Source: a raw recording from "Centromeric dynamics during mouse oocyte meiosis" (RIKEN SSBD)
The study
Confocal time-lapses of mouse oocytes in meiosis, covering SUMO, PIAS ligases, Sgo2 and PP2A at centromeres, and centromeric cohesion.

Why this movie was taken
It is one of a set comparing tagged SUMO2 and SUMO3 in a form that can be conjugated to proteins (gg) and one that cannot (ga). This is SUMO2 gg, going by the folder name, and one of two recordings in the session, probably consecutive parts. Green is tagged SUMO2; magenta is not named for this set but is probably H2B-mCherry (chromosomes). One field of 30 µm, 0.085 µm per pixel, shown as a maximum projection of 10 planes 2.7 µm apart, so depth is lost and objects at different heights can overlap. 112 frames, about 6.62 min apart, 0 to 734.3 min from the start of this recording; the meiotic stage at the first frame is not recorded and no treatment is stated. Whole-field jumps are probably microscope re-centring. Images are smoothed (gamma 0.8) with one fixed contrast per channel; a weak channel can show mostly background. Bleaching is uncorrected and one frame is missing (black).

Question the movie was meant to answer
Where is conjugatable SUMO2 in the oocyte relative to the chromosomes, and does its distribution or level change over time?

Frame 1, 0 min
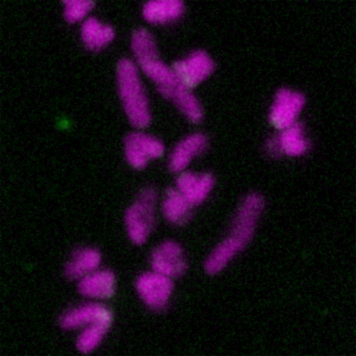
The mouse oocyte is carrying condensed, separate chromosomes that are not yet on a compact metaphase plate. Rods, bent and lobed bodies, some about 8 µm long, lie scattered in a loose band, marked probably by H2B-mCherry. They look most like bivalents in prometaphase I, though stage is unrecorded and overlap in the projection makes some ambiguous. In meiosis I, a bivalent is two homologues held by crossovers and arm cohesion; spindle microtubules pull their kinetochores to opposite poles. Separase then cuts arm cohesin, while Sgo2–PP2A protects centromeric cohesin, keeping sisters together until meiosis II. Mouse centromeres sit near chromosome ends.

SUMO2 is a small protein that E3 ligases such as PIAS help attach to targets; the gg form can be conjugated, so it can report where modified proteins accumulate, alongside free SUMO2. The recording asks whether that site or level changes.

For now SUMO2 is scarce. Faint patches mark a few chromosome ends and the apex of one V-shaped chromosome, consistent with centromeres, but no centromere marker confirms it. The absence of a bright nuclear pool fits an already dissolved nucleus, or simply low expression. One focus lies away from chromosomes; its identity is unknown.

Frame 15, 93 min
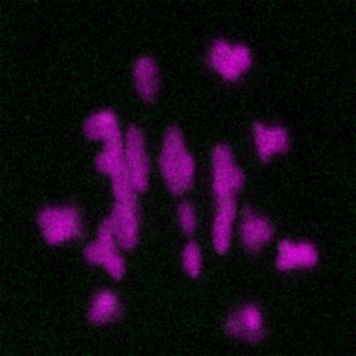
The oocyte's chromosomes are coming under a shared directional force, probably as microtubules organise into a bipolar spindle. The central rods, which lay at mixed angles, turned nearly parallel mainly between about 46 and 79 min, and several became slender or spindle-shaped, as expected of bivalents pulled from both ends. Compact, heart- and cross-shaped bivalents remain around them, either not yet stretched or seen at another angle. There is no plate and no separation of homologues, so this still fits prometaphase I, with arm cohesion resisting the pull. The spindle is unlabelled, so its axis is inferred from the chromosomes.

SUMO2 is being lost from the chromosomes. Patches on one compact bivalent on the right flank and on the cluster at the opposite end lasted until about 66 and 79 min, then dwindled, and by 93 min no clear spot remains. The surrounding cytoplasmic haze did not fall meanwhile, so bleaching alone does not explain this; deconjugation or release is more likely, with coarse depth sampling contributing. The off-chromosome focus came and went between frames while drifting toward the edge of the field, and is not seen after 53 min, so it may simply have left view.

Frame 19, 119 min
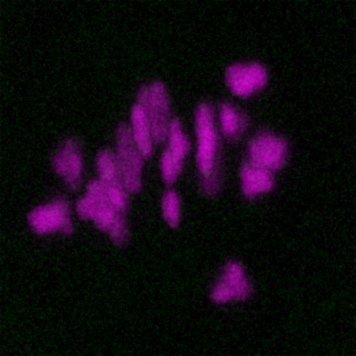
The oocyte's chromosomes are congressing: bivalents that were spread along the inferred spindle axis are gathering into an oblique band across it, while the central ones stay stretched nearly parallel to that axis. The two homologues of each are probably held by opposing microtubules, and the balance of pulling and polar pushing forces brings them toward the equator. The long left-hand file of chromosomes shortened from about 99 min, and a compact bivalent that lay beyond it moved in beside its neighbour by 106 min. The chromosomes on the opposite flank also drew together.

Alignment is uneven. Compact bivalents persist at the edges, and one remains several micrometres off the band. They may lack stable bipolar attachment, though some may simply be viewed end-on. In mouse oocytes, chromosomes often need repeated attachment correction during a long prometaphase I. No homologues have clearly separated.

SUMO2 shows only a brief, weak patch on the compact pair at the left rim around 106 min, and no focus on the congressing bivalents by 119 min. Congression therefore proceeds without detectable lasting SUMO2 enrichment here, although so weak a signal cannot show that SUMO2 is absent.

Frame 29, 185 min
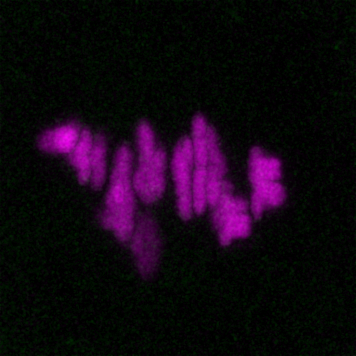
The oocyte is bringing most of its bivalents to the equator: they now lie side by side across the inferred spindle, in a looser, wider band than a tight metaphase plate. The isolated bivalent several micrometres away reached the right-hand group by about 132 min, a fast move suggesting it gained effective microtubule attachment. The other right-hand outliers drew in more slowly, with the upper one beside the band by about 165 min, and on the left one compact bivalent joined the band while another still caps its end.

Central bivalents remain narrow and parallel, consistent with homologues pulled to opposite poles but held by chiasmata and arm cohesion. The very long rods at 152–165 min may be overlapping neighbours. Compact bivalents still flank both ends and a faint, probably deeper chromosome extends poleward, so alignment is incomplete. No coordinated separation marks anaphase, fitting late prometaphase I.

SUMO2 shows a weak patch on the compact bivalents at the left rim at about 132–146 min, barely above background, and none that lasts to 185 min. The aligned bivalents show no detectable re-enrichment.

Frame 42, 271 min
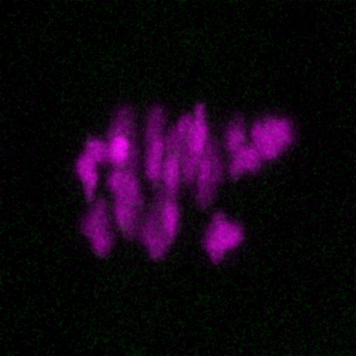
The oocyte is not holding a stable metaphase plate: bivalents stay under tension in the middle while those at the rim keep shifting along the inferred spindle axis. The central ones packed into a tighter parallel array by 198–212 min, when the faint poleward chromosome was no longer distinct, but by 271 min they lie in two staggered, overlapping tiers. This could be oscillation about the equator or spindle tilt in the projection; without a clean gap or two matching sets, it is not evidence of anaphase.

On the right, a column of compact bivalents broke up from about 225 min and spread along the axis by 258 min. Two or three then regrouped beside the upper tier, leaving one near the lower edge. Their compact shape suggests low tension, probably from unstable or incorrect kinetochore attachments still being corrected. Congression is thus reversible at the rim.

SUMO2 still shows no lasting chromosomal focus, despite these rearrangements.

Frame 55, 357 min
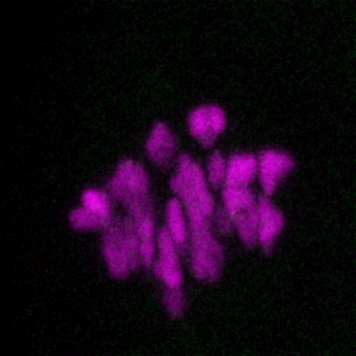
The oocyte gains and then loses chromosome alignment in this interval. Its staggered tiers merged by 284–298 min into long, parallel bivalents under tension, and by 318 min most formed the neatest band so far, with compact bivalents still off its right end. From 331 min the right side loosened. By 357 min a rounded bivalent and a small diamond-shaped body lie beyond one edge and a slender body beyond the other, spreading the group to about 18 µm along the inferred axis.

Unstable kinetochore attachments probably let bivalents slip poleward again; spindle tilt could exaggerate the spread. Some small bodies could be separated homologues, but pairing cannot be traced in projection, and without two matching sets this is not clear anaphase.

SUMO2 shows no lasting chromosomal focus even during the best alignment. Its faint haze now falls off on the left, perhaps because the oocyte's edge has entered the field.

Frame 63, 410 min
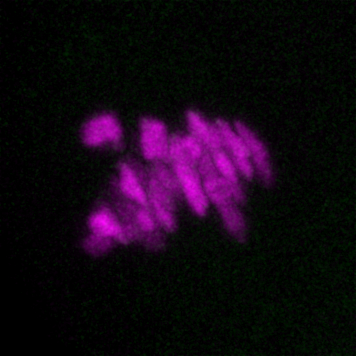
The oocyte is recovering alignment: bivalents on the right, compact and loosely arranged at 357 min, become slender and parallel between 377 and 404 min. This suggests that corrected kinetochore attachments now pull their homologues toward opposite poles. The diamond-shaped body rejoins the array by about 384–390 min, so it was more likely a displaced bivalent than a separated homologue. The compact left-hand chromosome merges with the band's end by 404 min.

Recovery remains incomplete. The rounded bivalent stays poleward throughout, and by 410 min a second compact body projects from the same side of the band. It has perhaps slipped off the equator, though tilt could have exposed it. Without two matching sets, this still fits prometaphase I.

The inferred spindle axis turns by roughly 20°, and the dark region that may mark the oocyte's edge shifts in the same sense, so the whole oocyte may have rotated.

SUMO2 shows no chromosomal focus on either aligned or stray bivalents.

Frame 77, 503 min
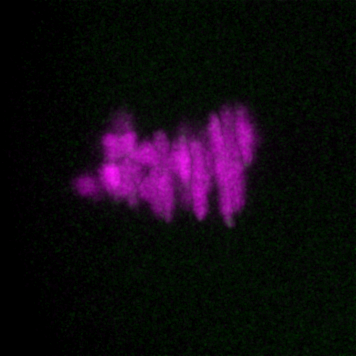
The oocyte gathers its bivalents into a more compact band, with most again stretched between opposite poles. By 423 min the rounded poleward bivalent is no longer isolated: it appears to have joined the compact pair at the left end, probably after gaining effective kinetochore attachment. The stray pair merges with the band by about 470 min, although one small body sits just beyond that end from about 483 min. The homologues remain together, so this fits late prometaphase or metaphase I, with arm cohesion still intact.

The inferred spindle axis turns back by roughly 20°, undoing the earlier turn, and the dark edge turns with it, favouring rotation of the whole oocyte.

SUMO2 is now returning to the chromosomes. Its signal over them climbs steadily through this interval and stands out more clearly from the cytoplasmic haze, which also brightens. A faint coat covers most bivalents, and small foci come and go along them and at their ends. The most persistent is at the poleward tip of a long right-hand bivalent, seen on and off from about 417 min and clearest at 490–503 min. A terminal centromere under tension is its likeliest site, but no marker confirms it. Rising amounts of tagged SUMO2 probably drive part of the increase; better focus could add some.

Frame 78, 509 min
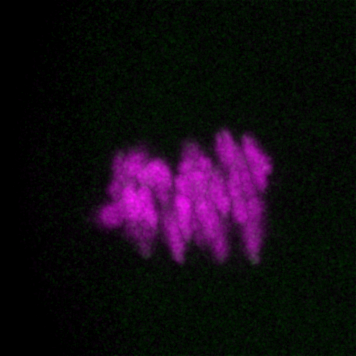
The oocyte is keeping its bivalents under bipolar tension, with no sign of anaphase. The band still spans about 11 µm along the inferred spindle axis, and slender bivalents bridge the equator without two matching sets pulling apart. The small body beyond the left end now touches its neighbours, and the faint body capping the upper left is no longer distinct, most simply because a slight tilt overlaps them in projection. The left end remains compact and disordered, so its attachments are probably less mature than those of the stretched bivalents.

The array moves as a unit by about 3 µm and its axis turns a few degrees, probably through re-centring plus spindle or oocyte rotation.

SUMO2 stays at the tip of the long right-hand bivalent, moving with it, which supports a chromosome-bound pool. The whole chromosome array also stands out faintly from the cytoplasm, with weaker traces at other poleward tips, consistent with both arm-associated and centromeric SUMO2 but not proof of either.

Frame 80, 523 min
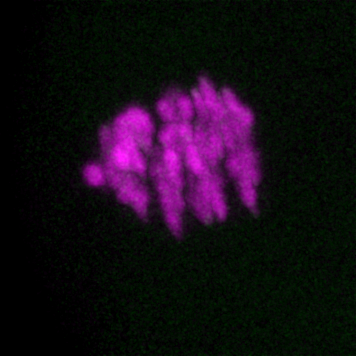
The oocyte's chromosome array is lengthening along the inferred spindle axis, from about 11.5 to roughly 13 µm, while its width barely changes. Bivalents are offset toward opposite poles: in the middle, two rounded bodies stand apart on the upper side by 523 min, while tapered bodies point the other way. This could be renewed stretching and staggering of bivalents, a tilting spindle, or the first separation of homologues as separase cuts arm cohesin. No continuous gap splits the band and several long bodies still bridge it, so anaphase I is possible but not shown.

The small left-hand body, about 1.8 µm across, stands out again. It is perhaps an end-on bivalent or a lone homologue with poor attachment.

SUMO2 keeps accumulating on the chromosomes: the coat over the array brightens slightly, in step with a modest rise in the cytoplasmic haze, and small foci mark several poleward tips on both sides. That fits terminal centromeres plus a broader chromosomal pool, fed by a growing supply of tagged SUMO2.

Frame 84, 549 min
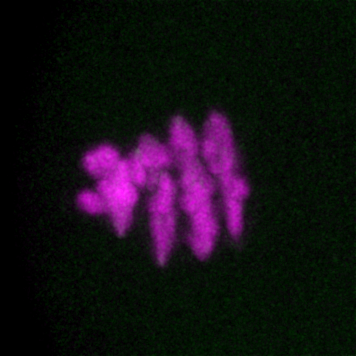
The oocyte is still holding its homologues together under tension, which makes the anaphase I considered at 523 min unlikely. In another oocyte of this set the homologues part within about 13 min, yet here over 26 min the array stays about 12.5–13 µm long and no two sets move apart. Bivalents instead line up end to end or overlap in a few long files. The gap beneath the rounded bodies in the middle is clearest at 536 min, is bridged at 542 min and partly reopens by 549 min, as expected from staggered bivalents shifting past each other or turning in projection.

The left end remains poorly aligned. Its small body merges with the cluster, and by 549 min a second rounded lobe projects beside it, perhaps another bivalent with unstable kinetochore attachment.

SUMO2 continues its slow rise on the chromosomes and in the cytoplasm. It now outlines the long files of bivalents, is strongest over the crowded left cluster, and forms small foci at several tapered tips on both poleward sides. The chromosomal signal stays well above the cytoplasm but grows no faster than it, so increasing tagged SUMO2 could account for the change.

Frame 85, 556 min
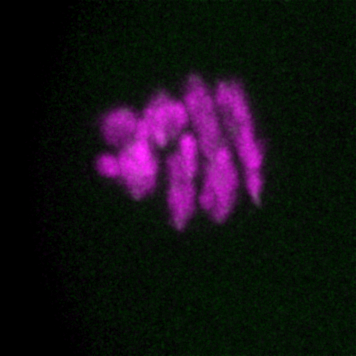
The oocyte still holds its homologues under tension without separating them. The array keeps its length of about 13 µm along the inferred spindle axis, while bivalents shift against each other within it. On the right, a broad upper body and a narrower lower one now look like one slender rod about 10 µm long, either a strongly stretched bivalent or two aligned end to end.

In the middle, the gap beneath the rounded bodies widens, and those bodies now form a hook with one end pointing toward the equator. The neighbouring files still bridge that level, so this remains local staggering or tilt, not clear anaphase I. The left cluster still looks poorly aligned, with its small body and rounded lobe both projecting.

The array and the dark edge move together, pointing to oocyte drift or re-centring.

SUMO2 coats the bivalents and forms small foci at several poleward tips, including the end of the long right-hand rod, and perhaps at the hook's inward end. These fit terminal centromeres. The slow rise on the chromosomes and in the cytoplasm continues through this step.

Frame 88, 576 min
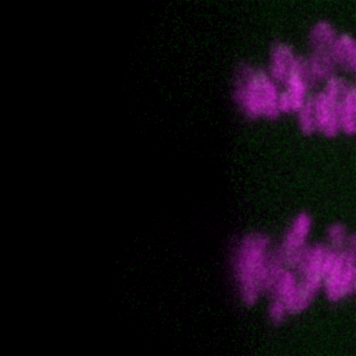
The oocyte enters anaphase I: homologues that were held together under tension part into two sets, which fits separase cutting arm cohesin. At 569 min the band already looked fragmented, with gaps on both sides of the equator, perhaps the first disjunction, although the long right-hand rod still bridged it. By 576 min a clear gap of about 6.5 µm has opened and the outer span has grown from about 14 to 25 µm, a little under 1 µm/min per set. This confirms the inferred spindle axis and supports the bivalent reading.

An arm on the lower set trails toward the equator. No laggard lies in the visible gap, but re-centring cuts off the right side. The cytoplasmic haze is notched between the sets, probably an ingressing cleavage furrow for polar body extrusion.

SUMO2 had kept rising on the chromosomes up to 569 min and now stays as patches on both separating sets at a similar level. It shows no detectable concentration between the sets.

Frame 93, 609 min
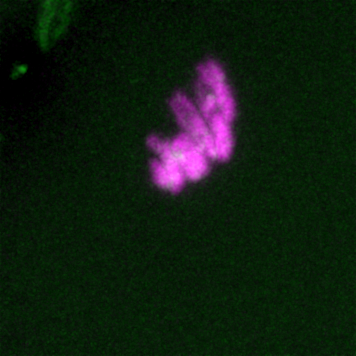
The oocyte is finishing anaphase I and cytokinesis has begun, while SUMO2 gathers strongly on the segregated chromosomes and then between the sets. The gap widens to about 14 µm by 589 min, roughly 0.5 µm/min, while slender rods, probably paired sisters, trail their arms toward the equator. The upper set then leaves the field. The tracked set, surrounded by cytoplasm and so probably retained in the oocyte, closes into a crescent as its chromosomes cluster.

On the chromosomes, SUMO2 brightens from 582 min, at first equally on both sets, with distinct foci at 582–595 min on ends and overlaps. By 609 min it covers the clustered set and its contrast with the cytoplasm has clearly increased. Clustering stacks chromosomes and adds some signal, but SUMO2 rises more than the chromosome label, so extra conjugation or recruitment is likely. Fixed oocytes likewise show SUMO-2/3 on anaphase I chromosomes (PMC11496499).

A faint SUMO2 band appears across the midzone at 589 min, beside the tip of the dark cleft. It strengthens by 595 min, and at 609 min two bright, converging stripes lie there. This supports the furrow reading and suggests a central spindle maturing into a midbody. Its target is open: that study found Aurora B but not SUMO-2/3 in the anaphase I midzone. The nearby focus is unidentified.

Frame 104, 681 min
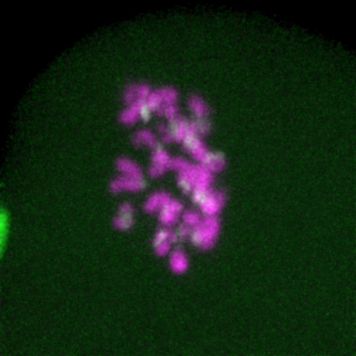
The oocyte passes from anaphase I straight toward meiosis II. Its chromosomes pack into a curved cluster about 11 µm long at 622–635 min, loosen gradually from 648 min, then spread quickly after 668 min to about 16 µm by 681 min. They stay condensed and SUMO2 fills no nuclear pool, so no nucleus appears to reform. The separate V-shaped and two-lobed bodies are probably dyads: sister arms have lost cohesion, while centromeric cohesion, protected in other work by Sgo2–PP2A, keeps sisters joined. Their scatter fits early prometaphase II, as a new spindle assembles near the cortex.

SUMO2 stays high on the chromosomes but changes pattern. A broad coat with weak foci at 622–635 min resolves into sharp foci, the first clear by 642 min and many by 668 min. Several remain at dyad ends or junctions at 681 min, consistent with centromeres, while the coat fades as the cluster opens. Unstacking chromosomes accounts for part of that fading. Cytoplasmic haze also rises, by about a third, but far less than the foci sharpen, so local redistribution or conjugation is likely.

The presumed midbody SUMO2 gains an intense focus at the cell edge by 648 min, probably reflecting compaction, though tracking is incomplete.

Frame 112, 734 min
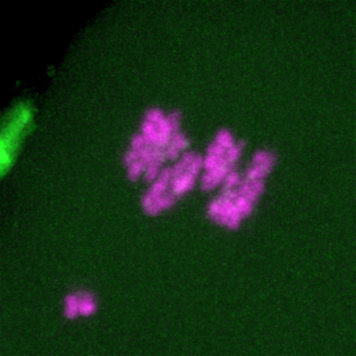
The oocyte is probably building a bipolar meiosis II spindle, and gathers its dyads toward the equator. They first scatter further, reaching about 24 µm along the inferred axis at 701 min, while central ones turn parallel. From 708 min most draw into a band, with two outliers on one side joining by 728 and 734 min. Sister kinetochores are probably gaining attachment to opposite poles, held by centromeric cohesion. One two-lobed dyad remains about 10 µm poleward of the band, and no two sets separate, so this is late prometaphase II.

SUMO2 foci stay visible on dyad ends or junctions until 701 min, then fade to pale, diffuse traces by 728–734 min. Cytoplasmic haze keeps rising meanwhile, arguing against bleaching; deconjugation or release from centromeres as dyads align is probable, though depth sampling could contribute. Chromosomal SUMO2 is thus transient: high from late anaphase I into early prometaphase II, then lost while free SUMO2 remains plentiful.

The presumed midbody remnant persists at the cell edge as a strongly SUMO2-rich, elongated body.

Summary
This mouse oocyte uses spindle forces and staged cohesion loss to halve its chromosomes. From 0 to about 93 min, scattered bodies, probably bivalents, came under opposing pulls as a spindle formed. Most reached the equator by 185 min, but alignment repeatedly slipped and recovered (225–503 min), probably through kinetochore attachment correction while arm cohesion held homologues together. At 569–576 min the homologues parted, consistent with separase cutting arm cohesin. A furrow probably followed. SUMO2, rising slowly on the chromosomes since about 410 min, increased sharply on the segregating sets from 582 min and collected in the midzone from 589 min. The set probably retained in the oocyte clustered at 622–635 min and never formed a visible nucleus. It scattered as dyads by 681 min, presumably held by protected centromeric cohesion, then most aligned on an inferred meiosis II spindle by 734 min, leaving one dyad poleward. Chromosomal SUMO2 sharpened into foci at 642–668 min and faded as dyads aligned. Sgo2, PP2A, PIAS and microtubules were not visualised, so their roles come from other work or inference.

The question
Yes, both distribution and level change. Tagged SUMO2 marks some chromosome ends at 0 min, is mostly lost by 93 min, and is near background until about 400 min. It then returns as a faint chromosomal coat with foci at some poleward tips, growing alongside the cytoplasm until 569 min. After homologues part, chromosomal signal outpaces the cytoplasm (582–609 min), becomes foci on dyad ends or junctions, probably centromeres (642–701 min), and fades by 734 min. The midzone and presumed midbody become and stay bright. A second SUMO2 gg oocyte that divides repeats this order: chromosomal rise, bright midbody-like body, foci, then loss. In the one non-conjugatable (ga) oocyte examined, the chromosomes match the surrounding cytoplasm until and through division, with no foci and only a faint midbody-like signal, so chromosomal enrichment probably needs conjugation; its division was abnormal, so it is an imperfect control. Cytoplasmic signal rises about tenfold in displayed brightness from 271 to 734 min here, and also rises in the ga oocyte, so expression explains much of that. Focus, bleaching and 2.7 µm plane spacing still limit absolute levels, and centromere identity needs a marker.

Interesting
1. The presumed midbody keeps a strong SUMO2 body from 648 to 734 min. In other work midbody proteins such as MKLP1 persist in a remnant between egg and polar body (PMC10654508), so SUMO-modified midbody proteins or trapped SUMO2 could persist too. Fixed oocytes showed Aurora B but not SUMO-2/3 in the anaphase I midzone (PMC11496499), so the target is open. I am confident of the accumulation, less so of its identity. Test with tubulin, MKLP1 and Aurora B markers and a SUMO E1 inhibitor.

2. Chromosomal SUMO2 surges at anaphase I, resolves into foci in early prometaphase II, then is lost as dyads align although cytoplasmic SUMO2 keeps rising. Conjugation could help reset centromeres between divisions, with deconjugation following biorientation. Confidence is moderate, helped by a second oocyte. Two other gg oocytes that did not divide still gained chromosomal SUMO2 as their cytoplasm brightened, so supply also matters. Test with finer depth sampling, a centromere marker, nocodazole to block attachment, and SENP or PIAS depletion.

3. Bivalents lose and regain alignment for hours, and anaphase I starts about 13–20 min after the left cluster still looked disordered at 556 min. The checkpoint may tolerate imperfect attachment, although tilt could mimic disorder; confidence is low to moderate. Test with kinetochore, Mad2 and tubulin imaging, tracking each bivalent in 3D and counting metaphase II chromosomes.

